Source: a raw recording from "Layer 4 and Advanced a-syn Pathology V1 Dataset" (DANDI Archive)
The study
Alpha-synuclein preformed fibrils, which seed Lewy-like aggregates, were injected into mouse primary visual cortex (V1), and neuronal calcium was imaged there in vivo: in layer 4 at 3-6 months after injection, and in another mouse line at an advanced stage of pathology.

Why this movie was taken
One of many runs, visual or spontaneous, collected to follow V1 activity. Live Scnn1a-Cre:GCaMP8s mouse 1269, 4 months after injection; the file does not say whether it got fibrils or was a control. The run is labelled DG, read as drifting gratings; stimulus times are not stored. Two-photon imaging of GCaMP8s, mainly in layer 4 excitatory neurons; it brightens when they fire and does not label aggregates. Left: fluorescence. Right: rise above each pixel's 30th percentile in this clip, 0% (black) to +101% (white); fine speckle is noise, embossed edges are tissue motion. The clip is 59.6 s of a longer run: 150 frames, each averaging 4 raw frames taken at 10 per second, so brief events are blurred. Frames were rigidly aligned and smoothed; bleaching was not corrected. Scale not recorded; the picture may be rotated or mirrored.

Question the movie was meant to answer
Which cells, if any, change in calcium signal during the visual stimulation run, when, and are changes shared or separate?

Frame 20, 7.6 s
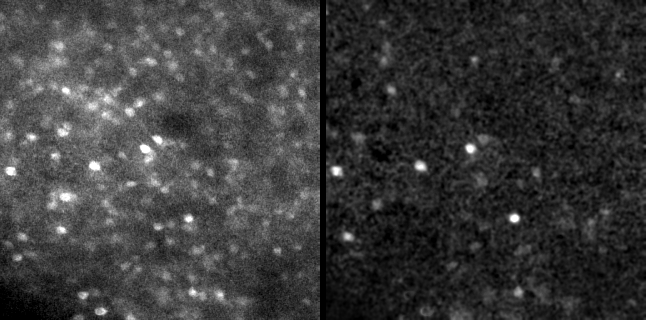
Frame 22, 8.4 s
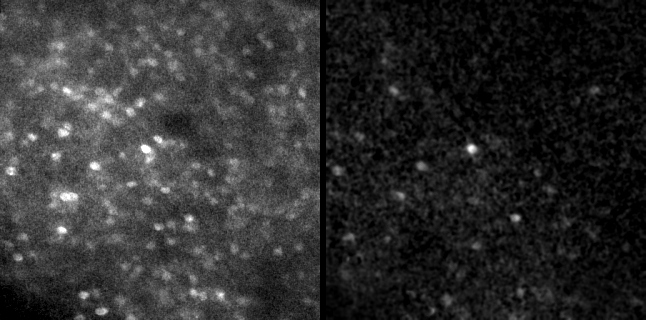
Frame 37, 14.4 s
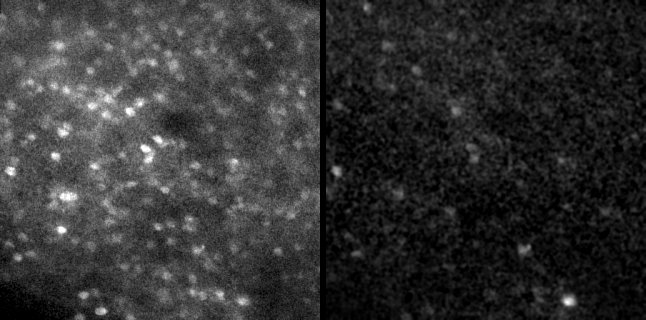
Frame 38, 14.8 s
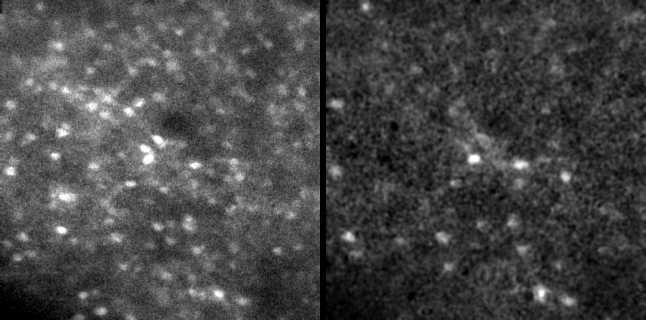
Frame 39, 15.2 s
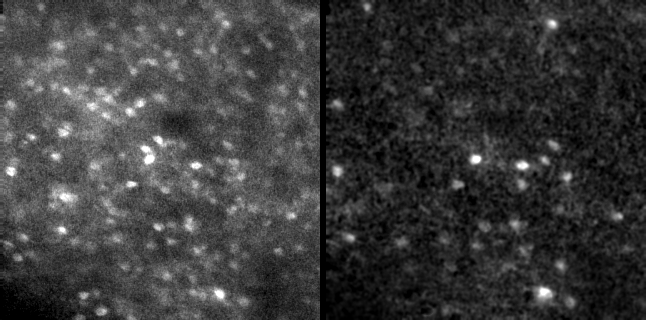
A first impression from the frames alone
Several different cell combinations return in the same order about 36-38 s later, as if the run contained a hidden stimulus cycle. Seen: the gap, left-edge and left-of-centre somata raised together at 6.8-8.4 s are raised together again at 42.0-42.4 s. The core neuron below the gap, a lower-edge soma and a right-edge soma of the 15-17 s set are together again at 53.2-54.4 s. Two adjacent lower-left cells active at 22.0-23.6 s reappear at 57.6-59.6 s. The left-edge and upper-left somata that accompany them at 23.6 s do so again at 59.6 s. Each pairing has a similar lag. The notes treat these as isolated returns. Established: a repeated grating sequence would re-engage tuned cells in a fixed order. Inference: this may be a trace of the missing stimulus schedule. Counter-evidence: the 18-20 s set is absent at 54-57 s, the broad 45-48 s ensemble has no counterpart in the lull near 8-11 s, and some members are also active at other times. The lag was found after the fact in a clip shorter than two cycles.

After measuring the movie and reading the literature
Cells follow a 4-second beat, not 37 seconds
Groups of visual-cortex neurons seemed to return in the same order after about 37 seconds, but measuring 162 active cells shows no reliable cycle of that length; instead a mostly shared 4-second beat appears in all four visual-stimulation clips examined and was not detected in the two clips without stimulation.

The first reader saw several groups of layer 4 neurons return about 36-38 s later and suggested a hidden stimulus cycle. The deciding tests, the stimulus log and the rest of the run, are not available. The named cells do brighten at the named frames, mostly 4-15 noise SDs above baseline, and the core, lower-edge and right-edge cells each match themselves best at 37.6-38.0 s.

The cycle built on them does not hold. The cells are busy (20-51% of frames) and the nine own best lags run from 20 to 39 s. Across 162 active cells the gap pattern does not come back (r=-0.05) and the other two return weakly, with better matches elsewhere. Two measures do favour the reader: 36-38 s is the fullest band for similar frame pairs and for cells' own best lags (34 of 162, 18 expected; both p about 0.07), and onset similarity there is nominally high (p=0.03). But a bump this large at some lag is expected in about 70% of surrogates. A repeat planted in a tenth of the cells would stand out, and none of five other movies shows the lag.

A different timing trace was found. Activity onsets are most alike at multiples of 4 s in four of four grating clips (three mice), with no significant comb in two spontaneous clips. Counts of cells with excess 4 s power are 44/162, 69/186, 54/199 and 69/201 against 1/156 and 8/268, and motion regression does not reduce them. Much of the beat is shared: removing the population mean leaves 22, 12, 14 and 37. Coarser measures were mixed, including a weak 4 s component in one spontaneous clip's brightness, and a rhythm of half a noise SD could be missed in spontaneous clips.

Could processing make it? Four-frame averaging at 10 Hz could fold a 2.25 or 2.75 Hz rhythm, such as breathing, to 4 s; but the averaging strongly damps these, and the period is 3.98-4.00 s in all four grating clips. Averaging, rigid alignment and encoding were the same for the spontaneous clips. The 60 s excerpt, however, could well create the 37 s impression, since it holds less than two cycles.

The likely cause, untested, is one grating trial every 4 s. Layer 4 responses to gratings are ordinary (PMC7092962) and shuffled order is established practice (PMC6971207), which would leave no fixed long cycle; no trial lag is shared between clips. The record gives no timing and no source paper was found. Injection status is unknown, so nothing bears on fibrils. Verdict: cell activity confirmed, 36-38 s cycle not supported; what remains is a technical fact of low novelty.

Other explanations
(a) Fixed sequence of 36 s (nine 4 s trials): predicts a tall 36 s tooth in DG runs; found p=0.65, 0.67, 0.49, 0.83 in 4 of 4. About 5%; a weak repeat in a few cells is not excluded in 60 s.
(b) The same grating happening to recur about nine trials apart under random order, so that some pairings (core, lower-edge, right-edge) are real stimulus repeats without a cycle: untestable without the log; about 40% for at least one pairing.
(c) Arousal or running recruiting the same cells: no behavioural data; compatible with slow blocks in the similarity matrices.
(d) Light leak, motion or sampling making the 4 s beat. Motion: regressing out shifts does not reduce it, although this movie has 2.6x 4 s power on one axis. Leak: amplitude mostly scales with tissue brightness, but with offsets of 0.8 of 2.8 units here and 3.4 of 10.9 in rec_16239067, so a partial contribution there is possible, and much of the beat is shared. Sampling: see the full report. About 10% together.

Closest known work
Nearest opened: PMC7092962 (passages): drifting gratings in mouse V1, about 90% of layer 4 cells responsive, 6.5 s stimuli with 13 s blanks. Same: many layer 4 cells driven by repeated gratings. Differs: known timing, slower trials, no fibril study. PMC6971207 (opened, passages): layer 4 V1 calcium imaging, including a Scnn1a-Cre endoscope experiment; eight directions shown pseudo-randomly, 3 s grating and 5 s grey. Same: shuffled order is an established design, which would leave a trial beat but no fixed longer cycle. Differs: known stimulus, 8 s trials, no fibrils. PMC8643497 (opened, passages): fibril-seeded mice, layer 2/3 somatosensory cortex, raised activity and synchrony; no gratings. PMC8376248 (abstract in search only): ensembles in mouse visual cortex recurring over weeks. Left as new: nothing biological; only the recovery of a probable 4 s trial interval for these files, whose record does not give it.

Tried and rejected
Population similarity of dF/F and onsets against block-permuted time. Fixed 4 s trial windows and trial-by-trial correlation: no consistent trial lag. Summed onset counts did not isolate the beat: best periods were 6.2 s (main) and 7.1 s (rec_16239251, where 4 s was below its null), and spontaneous rec_16239326 was slightly above its null at 4 s (0.117 vs 0.098); the circular-shift null was too lenient. Whole-field brightness: peak 10 s in main, 4 s in the other three DG clips, but also a 4 s bin (19% of power) in spontaneous rec_16239326. Common stimulus phase from raw frame numbers: peaks at 3.0, 0.2, 0.7, 1.45 s modulo 4 s, not aligned. Split-half reliability of each cell's own 4 s profile: 0.15-0.34, only slightly above other shifts, so no claim on cell-specific phases. Same-mouse field registration failed. Sensitivity in spontaneous clips: a planted 4 s rhythm of 1 noise SD in 30% of cells is found (50/156, 77/268), but 0.5 SD is missed in one (2/156) and partly found in the other (25/268), so a weak rhythm there is not excluded.

